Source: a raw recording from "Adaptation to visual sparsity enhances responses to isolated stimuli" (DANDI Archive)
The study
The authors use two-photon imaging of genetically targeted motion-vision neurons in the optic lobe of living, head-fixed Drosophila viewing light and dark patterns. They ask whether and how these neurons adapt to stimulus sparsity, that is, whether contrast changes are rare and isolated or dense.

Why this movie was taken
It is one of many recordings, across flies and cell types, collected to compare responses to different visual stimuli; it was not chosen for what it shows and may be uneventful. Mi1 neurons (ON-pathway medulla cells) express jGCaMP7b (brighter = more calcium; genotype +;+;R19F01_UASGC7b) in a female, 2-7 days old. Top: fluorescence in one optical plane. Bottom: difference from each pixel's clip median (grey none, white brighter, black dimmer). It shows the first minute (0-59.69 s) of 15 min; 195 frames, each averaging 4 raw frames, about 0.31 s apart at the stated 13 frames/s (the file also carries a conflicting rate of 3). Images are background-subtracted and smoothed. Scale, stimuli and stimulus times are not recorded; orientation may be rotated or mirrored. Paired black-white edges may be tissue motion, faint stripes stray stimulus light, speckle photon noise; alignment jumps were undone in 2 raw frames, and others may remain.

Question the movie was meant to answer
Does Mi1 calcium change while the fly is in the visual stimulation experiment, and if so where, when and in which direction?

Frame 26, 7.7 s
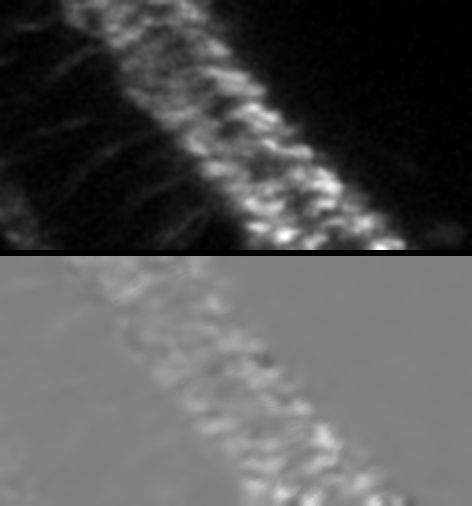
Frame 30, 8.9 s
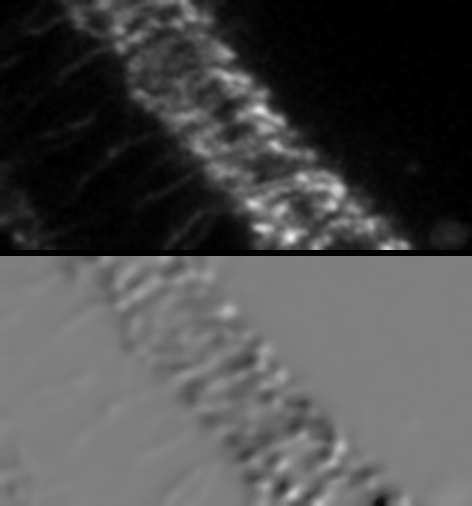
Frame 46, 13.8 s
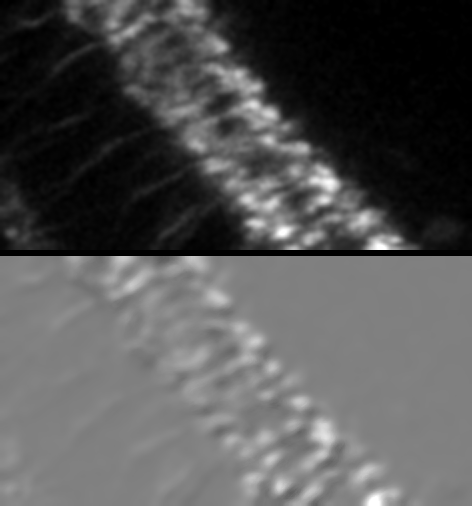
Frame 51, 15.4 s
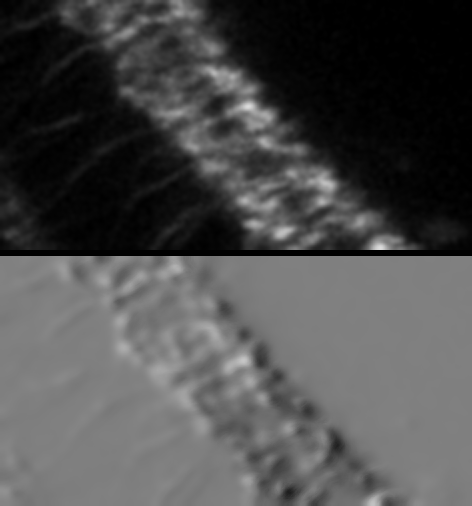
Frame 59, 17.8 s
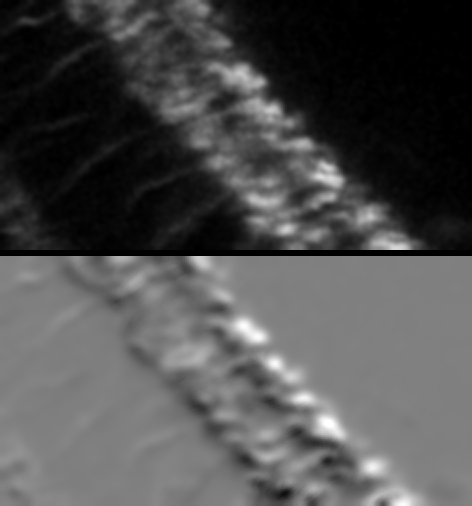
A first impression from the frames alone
Shared calcium rhythm of about 2 s for seven crests, then absent for the rest of the clip. Seen: crests at 3.7, 5.8, 7.7, 9.8, 12.0, 13.8 and 16.0 s. Terminals and axons change in proportion while the arbor pattern stays recognizable, and the rhythm passes through a tissue slide at 11.4-12.3 s without losing phase. The faint rounded body does not share it. Known: Mi1 depolarizes to brightness increases, so a repeating wide pattern could drive it. Inference: either a stimulus block ending near 17 s or an internal rhythm. If the file's conflicting rate of 3 frames/s is right, the period is about 8.9 s, which would change which stimulus could match.

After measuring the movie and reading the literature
Visual neurons pulse in time with leaked light
Near the start of one recording from one fly, calcium in light-sensing Mi1 neurons rises and falls seven times, about every 2 seconds, alongside seven pulses of faint background light that probably leaked from the visual display, so the rhythm is most likely an ordinary response to a stimulus.

The test that would settle the cause, alignment to the stimulus log, cannot be run: the record has none. What follows is one fly, one movie, seven cycles.

Mi1 neurons carry brightening signals in the fly's motion pathway. Between 3.7 and 17 s their calcium rises and falls together seven times, then stops doing so. The crests are where the first reader put them; the period is 2.08 s and the amplitude about 10%. All 36 band blocks have a stronger rhythm then than in any later window. Axons follow (r 0.78). The faint rounded body does not (r -0.03), although it does follow later slow changes (r 0.67), which are therefore partly optical or tissue effects. Lateral motion lacks the rhythm; sharpness has only a weak component.

The dark upper-right background brightens and becomes noisier in seven pulses of about 1 s, and all seven calcium crests fall in the first or second frame of a pulse. Both end together. Their correlation, 0.76, exceeds all 92 later comparison windows. Scattered calcium signal is too small to explain the pulses. Since the record warns of stray stimulus light, I infer that a block of seven stimulus cycles drove the rhythm. An internal rhythm is unlikely. The noise pulses are clear in three of eight dark regions, moderate in two and weak in three, so the leakage is seen mainly in the upper right.

Could processing have made this? Averaging four frames cannot create a 2 s cycle, but hides fast onsets. Background subtraction would shift all pixels equally, whereas the change scales with brightness. Detector gain loss under light has the right sign, but the estimated leak is only about 20 units against 3000, the body does not dip, and regions differ in phase. The excerpt shows one minute of 15.

One result goes against a plain ON response. Calcium falls while leaked light is high in seven of seven cycles and in 34 of 36 blocks. Published Mi1 recordings show a rise and plateau (PMC13211874), and in another fly's movie one background step went with a threefold rise. Leaked light may not show what these columns saw; surround or feedback inhibition is another possibility. Neither was tested.

None of five other movies repeats it, and only one covers a first minute. The source paper could not be read. This is most likely an ordinary stimulus response; what is left is its unexplained sign, and that background noise recovers part of the missing stimulus timing.

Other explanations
1) Internal rhythm (about 3%): would not produce background noise pulses that outlast the calcium crest and end with the block; not tested in darkness.
2) Tissue or depth motion (about 1%): lateral and similarity traces lack the period; sharpness has a weak component, R2 0.18-0.20.
3) Detector gain sag under leaked light (about 3%): would be a multiplicative fall during light, which is the sign seen, and near-uniform relative amplitude is compatible. Against: extra variance implies only about 20 raw units of leaked light against 3000 in the band (rough, from smoothed, clipped, 8-bit data); the body shows no modulation; regional ratios to the band keep a rhythm up to 6-7% (se 0.8%). No direct gain test possible.
4) Background over-subtraction (under 1%): additive and equal everywhere; modulation instead scales with brightness.
5) Background pulses are scattered Mi1 light (about 2%): out-of-window slope predicts 0.2 units, in-window SD is 1.6.
6) Wrong time base: at 3 frames/s the period would be about 8.9 s; same cause. Not testable here.

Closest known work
Nearest opened: PMC13211874. Same: Mi1 calcium under periodic full-field flashes (5 s ON, 5 s OFF). Differs: GCaMP6f, known stimulus; calcium rises at light onset, settles to a plateau and returns at offset, the opposite of the apparent sign here. Left as new: only this particular seven-cycle block and its unexplained sign.
PMC8967382 (opened): L1-L3 hyperpolarize at light onset and depolarize at offset; cites Mi1 contrast adaptation (Matulis 2020, not opened).
PMC7485980 (opened): L2 flashes. PMC8371135 (opened): Tm9 and Tm4 flashes. Both different cells.
PMC6079023 (abstract only): inhibiting Mi1 through L1 lowers Mi1 calcium; no visual rhythm.

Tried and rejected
Moving-edge reading: phase along the band is V-shaped (1.61, 1.53, 1.39, 1.44, 1.52, 1.53, 1.65, 1.79 s), not a sweep. Dark-region noise left of the band did not follow the upper-right noise (r 0.09); repeated over 8 regions, mixed as reported. My first surrogate test used one lag direction only; repeated in both, same result. A separate ON transient at pulse onset: the first-frame rise (1-18%) only continues the preceding climb, so 0.31 s averaging cannot separate them. Searches for the paper or a published 2 s Mi1 rhythm found none.

